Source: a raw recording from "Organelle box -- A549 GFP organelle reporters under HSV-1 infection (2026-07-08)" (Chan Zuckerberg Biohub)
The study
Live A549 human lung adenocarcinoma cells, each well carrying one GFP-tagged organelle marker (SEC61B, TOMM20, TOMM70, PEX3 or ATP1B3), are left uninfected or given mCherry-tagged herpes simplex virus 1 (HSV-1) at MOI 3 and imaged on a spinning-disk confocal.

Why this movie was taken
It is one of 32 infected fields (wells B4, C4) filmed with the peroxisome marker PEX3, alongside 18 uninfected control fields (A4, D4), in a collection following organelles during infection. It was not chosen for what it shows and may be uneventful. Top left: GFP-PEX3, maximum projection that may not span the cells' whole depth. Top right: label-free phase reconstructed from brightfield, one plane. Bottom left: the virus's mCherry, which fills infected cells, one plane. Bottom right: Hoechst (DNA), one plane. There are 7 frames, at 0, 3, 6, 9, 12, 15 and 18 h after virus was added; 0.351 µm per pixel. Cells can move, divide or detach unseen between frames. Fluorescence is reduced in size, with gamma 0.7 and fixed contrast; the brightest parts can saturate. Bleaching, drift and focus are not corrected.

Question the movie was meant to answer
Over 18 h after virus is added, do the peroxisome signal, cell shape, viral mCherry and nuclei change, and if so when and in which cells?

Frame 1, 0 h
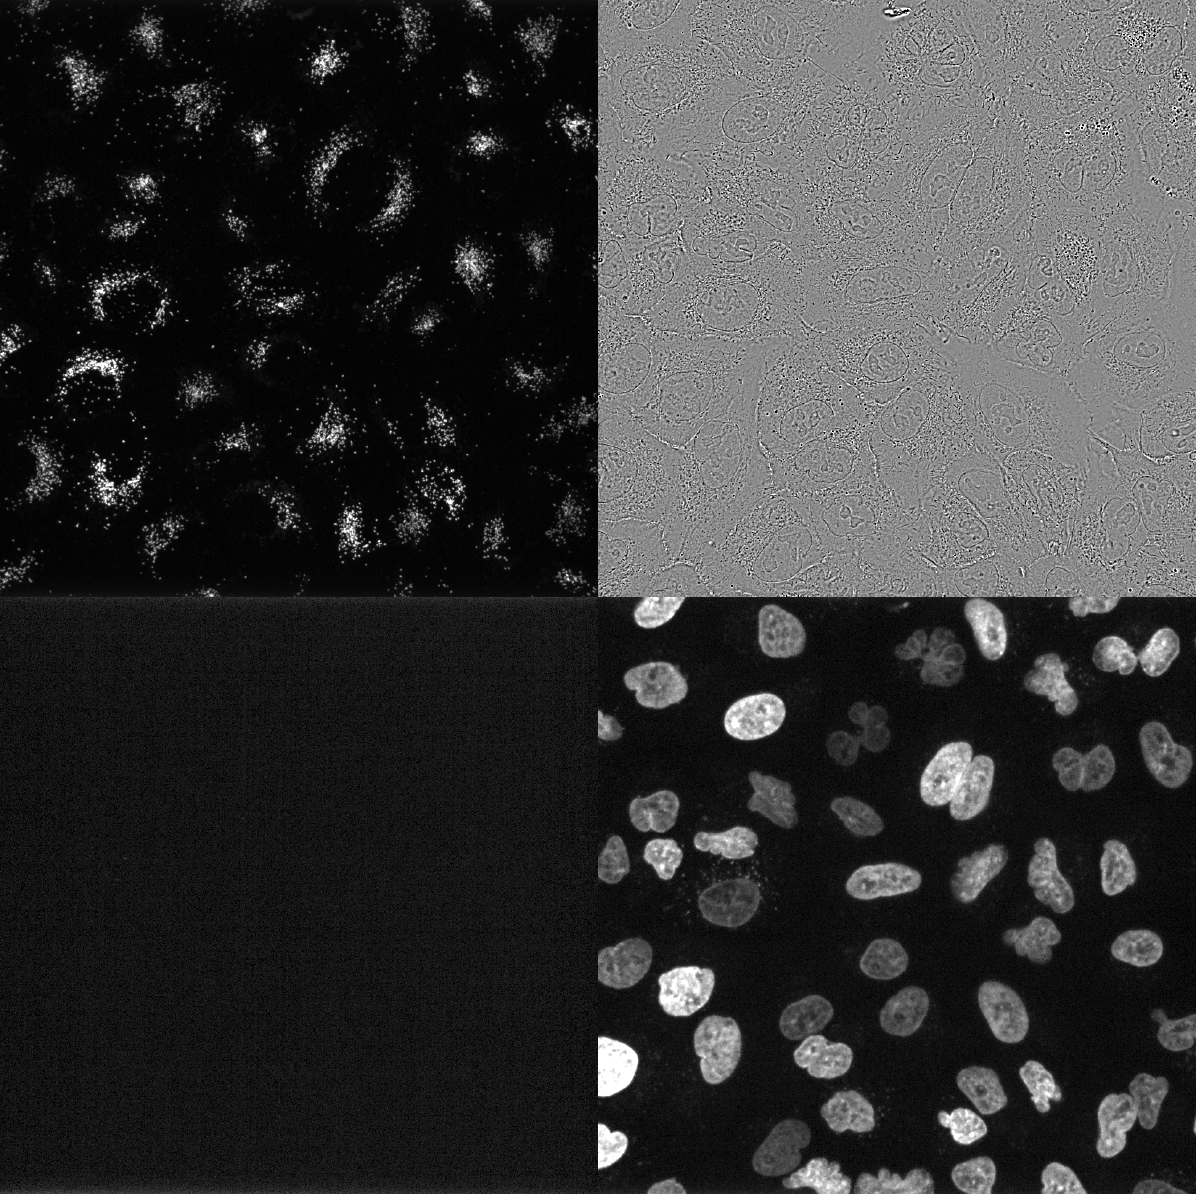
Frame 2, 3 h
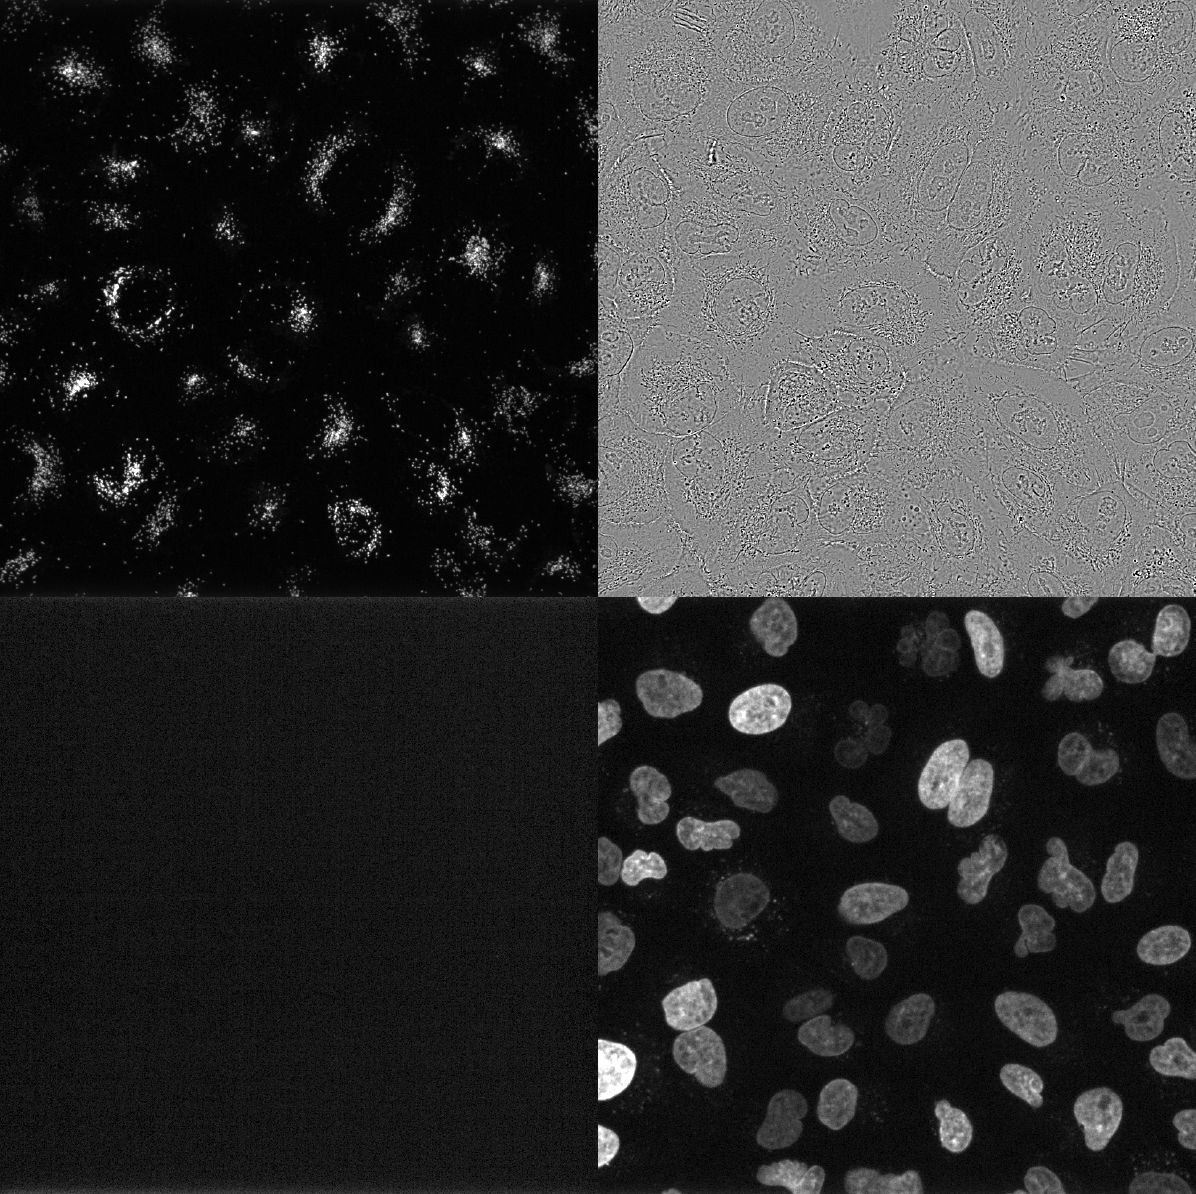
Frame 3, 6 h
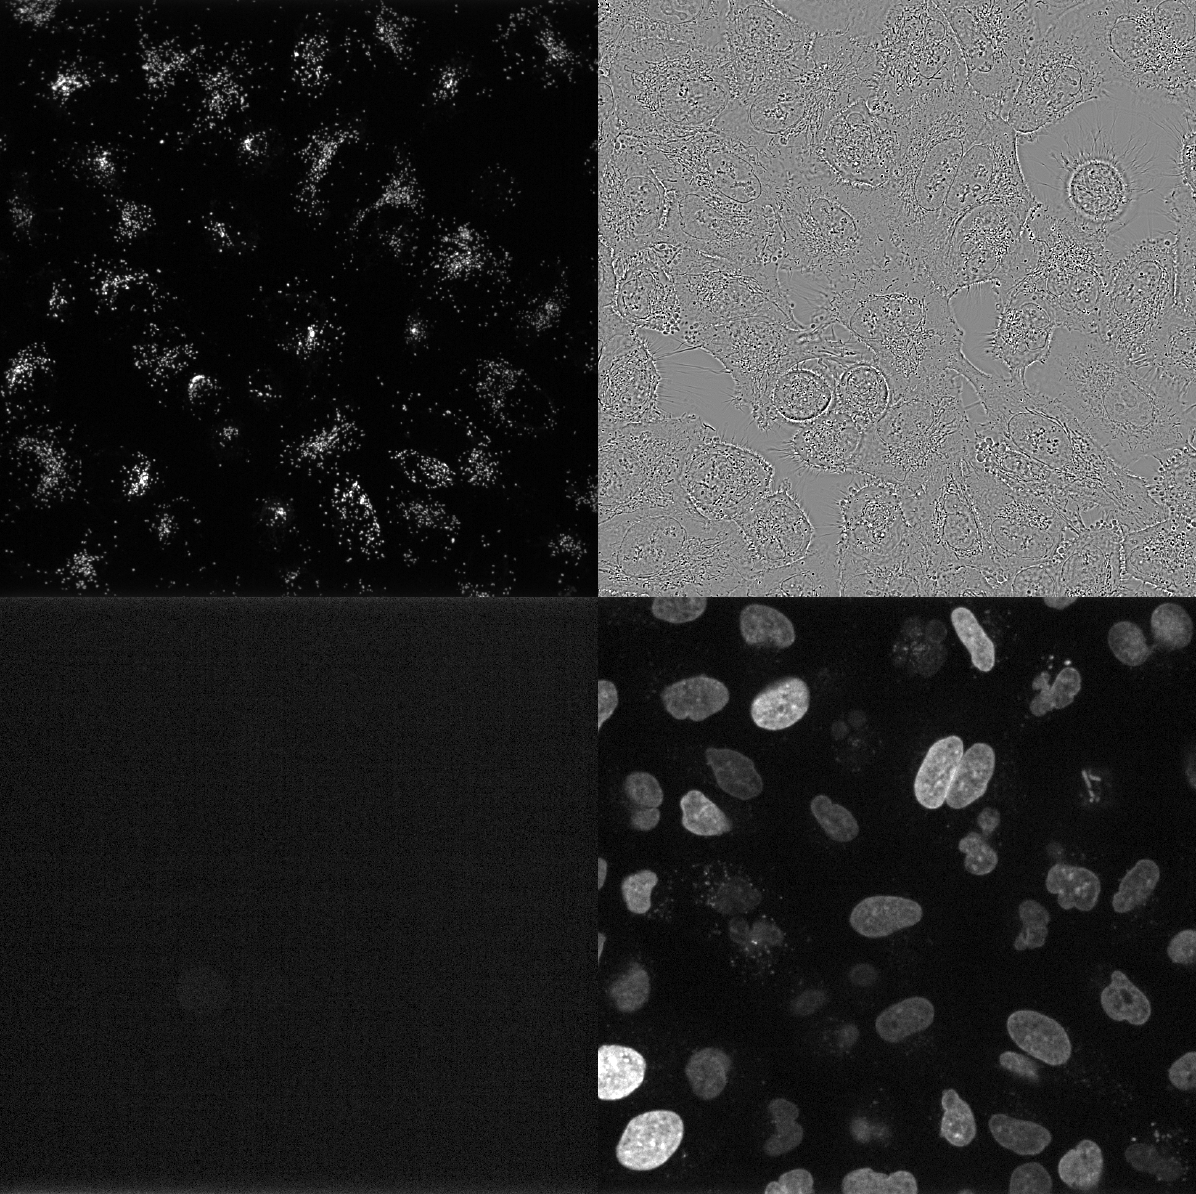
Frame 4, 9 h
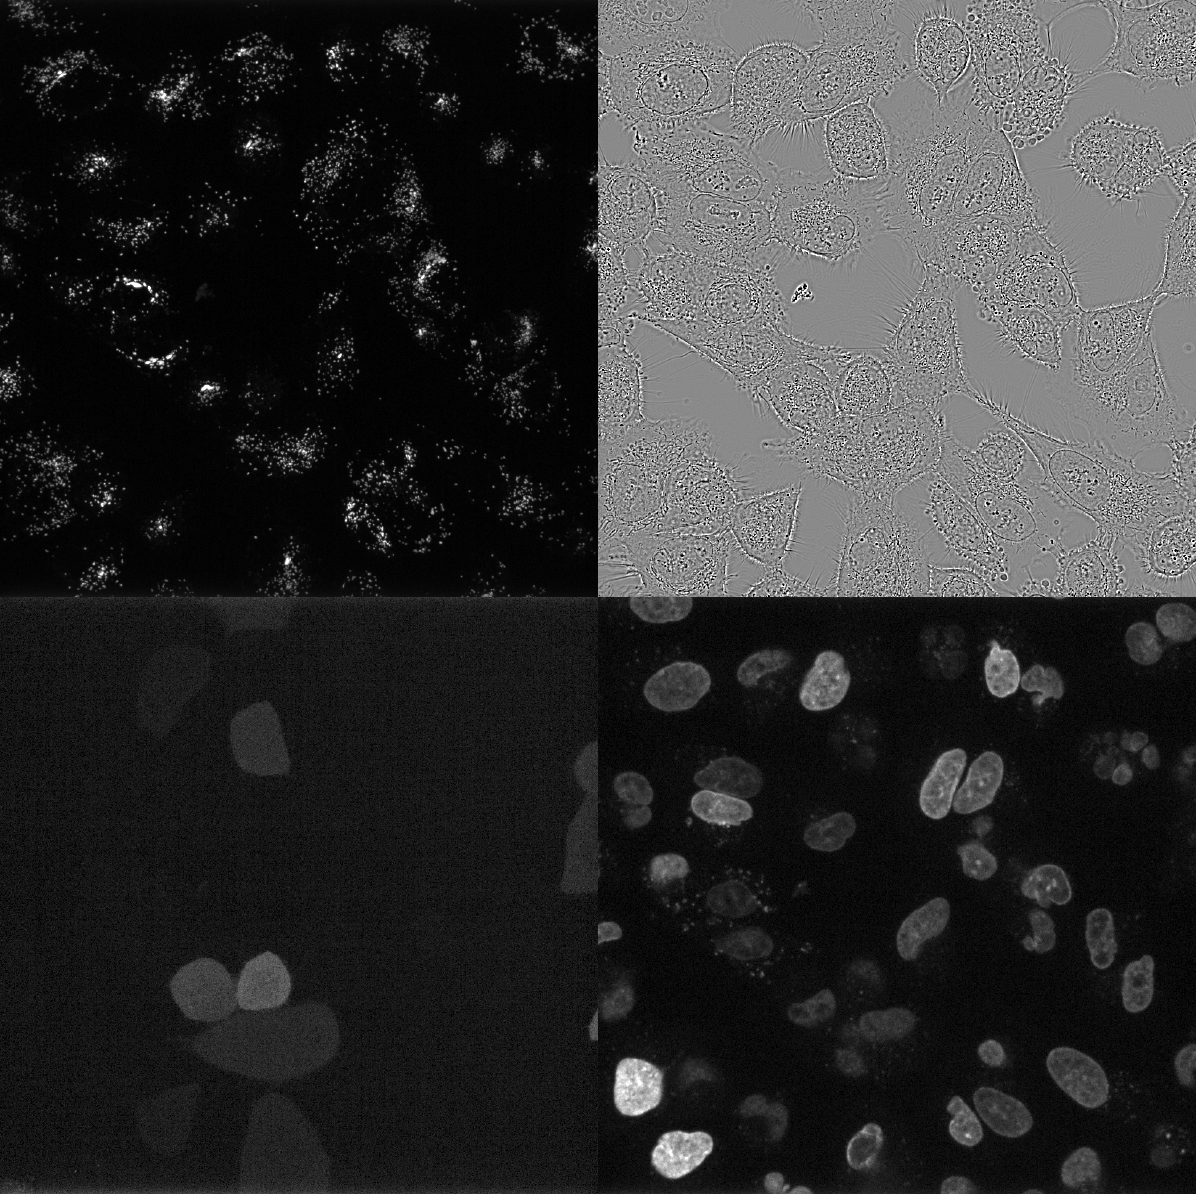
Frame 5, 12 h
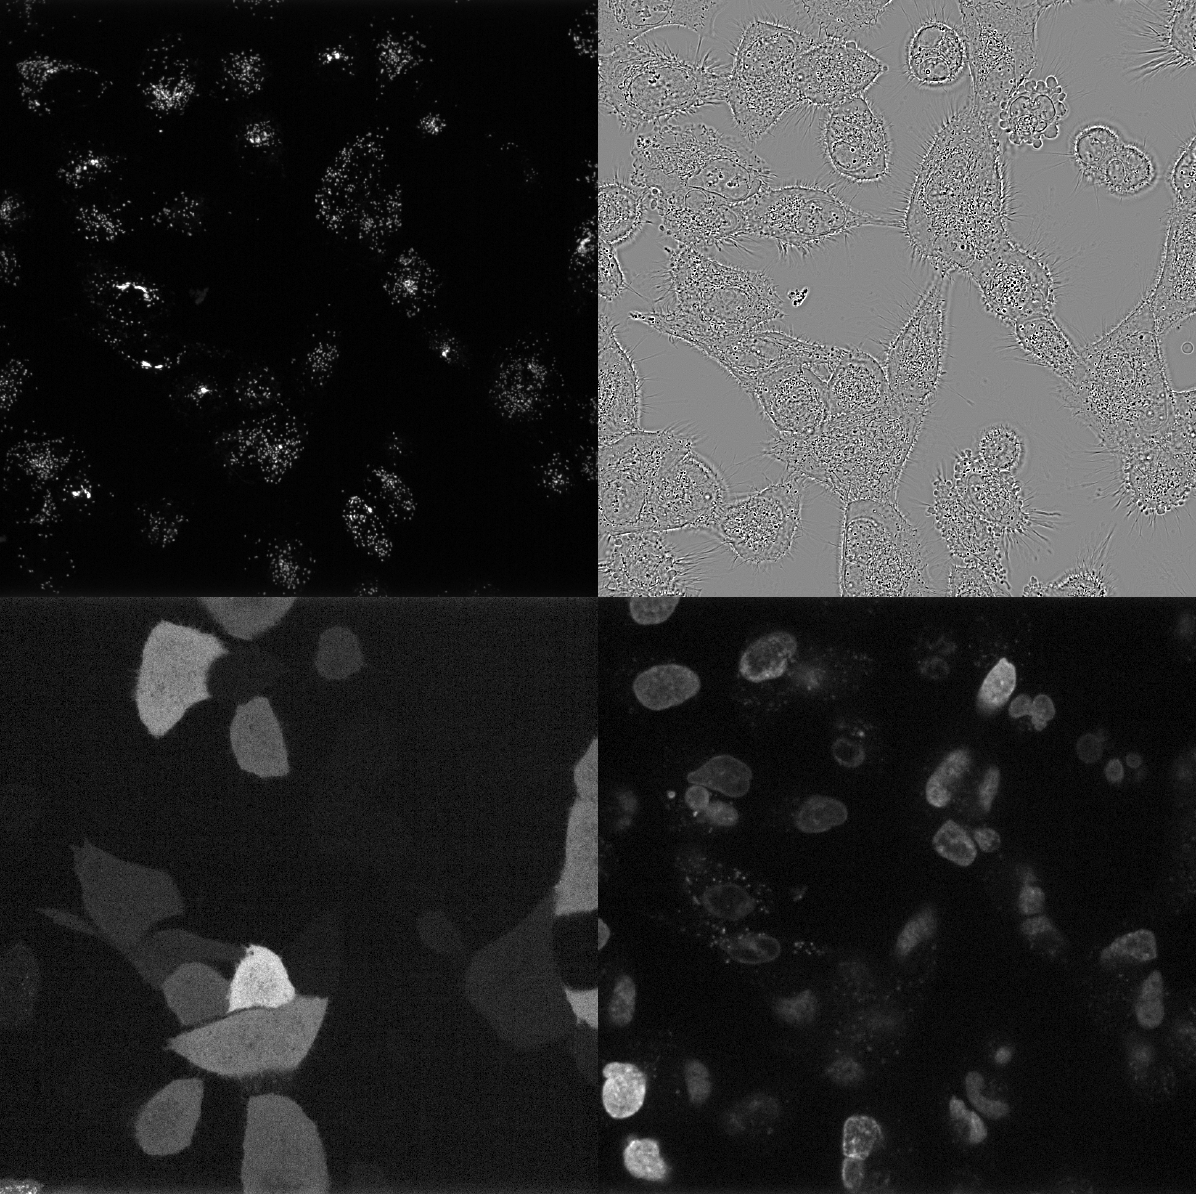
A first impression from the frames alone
The PEX3 arcs may come from crescents present before infection, in a cell that also carries extranuclear Hoechst specks. Seen: PEX3 forms arcs at 9 h, smooth lines at 15 h and compact bars at 18 h beside two faint nuclei. At nearly the same position, PEX3 already forms a crescent at 0 h and an open ring at 3 h. The Hoechst panel there shows a large, dim nucleus with small specks around it from 0 h, still present at 12 to 18 h. mCherry there is weak and late. Inference: these may be unusual giant or senescent-like cells, with specks from lysosomal dye, lipofuscin or cytoplasmic DNA. Virus may then remodel an existing perinuclear peroxisome array into near-continuous lines, by elongation, by alignment on the envelope, or by PEX3 entering other membranes. Notes treated the arcs as arising at 9 h and did not link them to the specks.

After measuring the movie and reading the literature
Peroxisome lines by the nucleus, with or without virus
In one herpes-infected field, peroxisomes that already curved around a nucleus before infection ended as a short bright line in each of two neighbouring cells, but an uninfected cell in a control field formed the same kind of line over the same hours, so the virus need not be the cause.

The test that mattered most went against the finding's viral reading. In the uninfected field D4_8 one cell has a perinuclear peroxisome cluster from 0 to 6 h, an arc at 9–12 h and a smooth bar against its nucleus at 15–18 h. At the threshold used for the focal cells it is 29.6x6.2 px with CV 0.30, against 27.5x5.4 px, CV 0.21 and 25.9x5.3 px, CV 0.32. That meets the first reader's own refuting condition: uninfected fields form the same lines. I had first reported none, because my line detector missed it.

The rest of the observation partly holds. A crescent of separate puncta lies round a large dim nucleus at 0 h and an open ring at 3 h, so the arcs did not start from nothing at 9 h. Such crescents are also seen in controls. But there is one such nucleus at 0 and 3 h; at 6 h there are two, each a little over half the area, each with its own peroxisome cloud. Division is the likelier reading. Against it, no mitosis was caught, a neighbour moved, and Hoechst fell less than field dimming would predict.

At 15–18 h each of the 2 cells keeps one line about 9–10 µm long. The upper line holds together at higher thresholds; the lower breaks into short pieces. The projection, reduced sampling and saturation could merge packed puncta into such a line. A synthetic arc of up to 30 dim puncta did not copy the upper line, but brighter or denser puncta were not tried. Tubules, packed puncta and other PEX3 membrane stay open.

What does differ with infection is loss of PEX3 signal: the field sum falls by about two thirds in 3 of 3 infected movies and not in 3 of 3 opened controls. This is well-level evidence from few wells, with overlap of fields possible, and cell loss is not separated from loss per cell. Bright late clumps or arcs also occur in 2 of 2 other infected movies by eye, uncounted by cell, and no long line was found there.

The specks need no special cell type: extranuclear Hoechst specks rise to higher counts in controls than in infected fields, which fits dye in vesicles. That is inference without an unstained control.

The record has no paper. The nearest paper opened, PMC7948757, found no obvious relocation and no size change of peroxisomes, except possible late clustering. What is left is a description of three cells, one uninfected. A count of lines per cell in all 50 fields, from full stacks, would be the next step.

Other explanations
1. HSV-1 causes the lines (about 10%). For: they appear late, as mCherry rises. Against: the D4_8 uninfected cell; 0 long lines in 2 other infected movies; crescent precedes infection.
2. Projection or edge-on overlap of ordinary puncta, with no organelle change (about 30%, compatible with the main reading). For: maximum projection, reduced sampling, saturation; lower line breaks up at a higher threshold. Against: placing 6–30 typical isolated puncta on an arc gave 0% of runs with length >=24 px and CV <=0.22, and at most 12% with CV <=0.32. That test used dim isolated puncta (median 0.26, below the 0.3 threshold), so it disfavours sparse overlap only.
3. Elongated or fused peroxisomes (about 20%). For: smooth upper line. Against: beaded lower line, saturation.
4. PEX3 in ER or nuclear envelope (about 10%). For: lines at the nuclear edge. Against: short bars, not rims.
5. Focal cells: division between 3 and 6 h (about 60%) or arrival or hidden nucleus (about 40%). For division: areas and PEX3 sums near half, mCherry in step. Against: no mitosis seen, one-plane Hoechst, neighbour moved and gap opened. Hoechst sum 239–255 becomes about 204 while the field median falls about 45%, more than dimming predicts for one nucleus split in two.
6. Senescent cells with cytoplasmic DNA or lipofuscin (about 5%). Against: specks grow in controls as much or more (D4_1 107 to 618, A4_4 42 to 295, D4_8 82 to 567; infected 111–158 at 18 h); simpler as dye in vesicles, though no unstained control exists. The D4_8 cell also carries specks, but its nucleus is very bright, not dim.

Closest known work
PMC7948757 (opened by passages) is nearest: HSV-1 reporter, catalase-labelled peroxisomes in fibroblasts. Same virus and organelle. No obvious change in location except possible late clustering near gC compartments, perhaps from rounding; no significant size change. It differs in cell, marker and fixed imaging, and the passages read report no perinuclear lines. Captions to Fig. 4 and Fig. S6 concern peroxisomes; not seen.
PMC9366835 (opened by passages): contact sites in HCMV with HSV-1 comparison; says HSV-1 increases peroxisome biogenesis. Differs: no lines in passages read.
PMC5320731 (opened): VP16 and peroxisomal MAVS signalling; no morphology in passages read.
PMC10551450 (not opened): HCV alters peroxisome morphology and number.
PMC12238565 (not opened): high Pex3 clusters peroxisomes in yeast, a possible tag effect here.
Left as new: only the description of perinuclear PEX3-GFP lines in 3 A549 cells, 1 of them uninfected.

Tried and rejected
My first report said late lines were absent in controls. That was wrong: the strict detector gave 4 late hits in the main movie and missed the D4_8 bar, which I saw by viewing the control frames and measured. It also gave late A4_4 and early control hits, mostly crowded puncta. Skeleton length, fused area and isolated contrast do not separate lines from crowding. A last relaxed detector missed the focal bars at 15–18 h, because curved bars fail its solidity test, so its zeros count for nothing. The synthetic packing test is limited by its dim puncta. Specks as a mark of these cells: rejected. Drift: debris near x 200, y 290 stays put from 9 h.

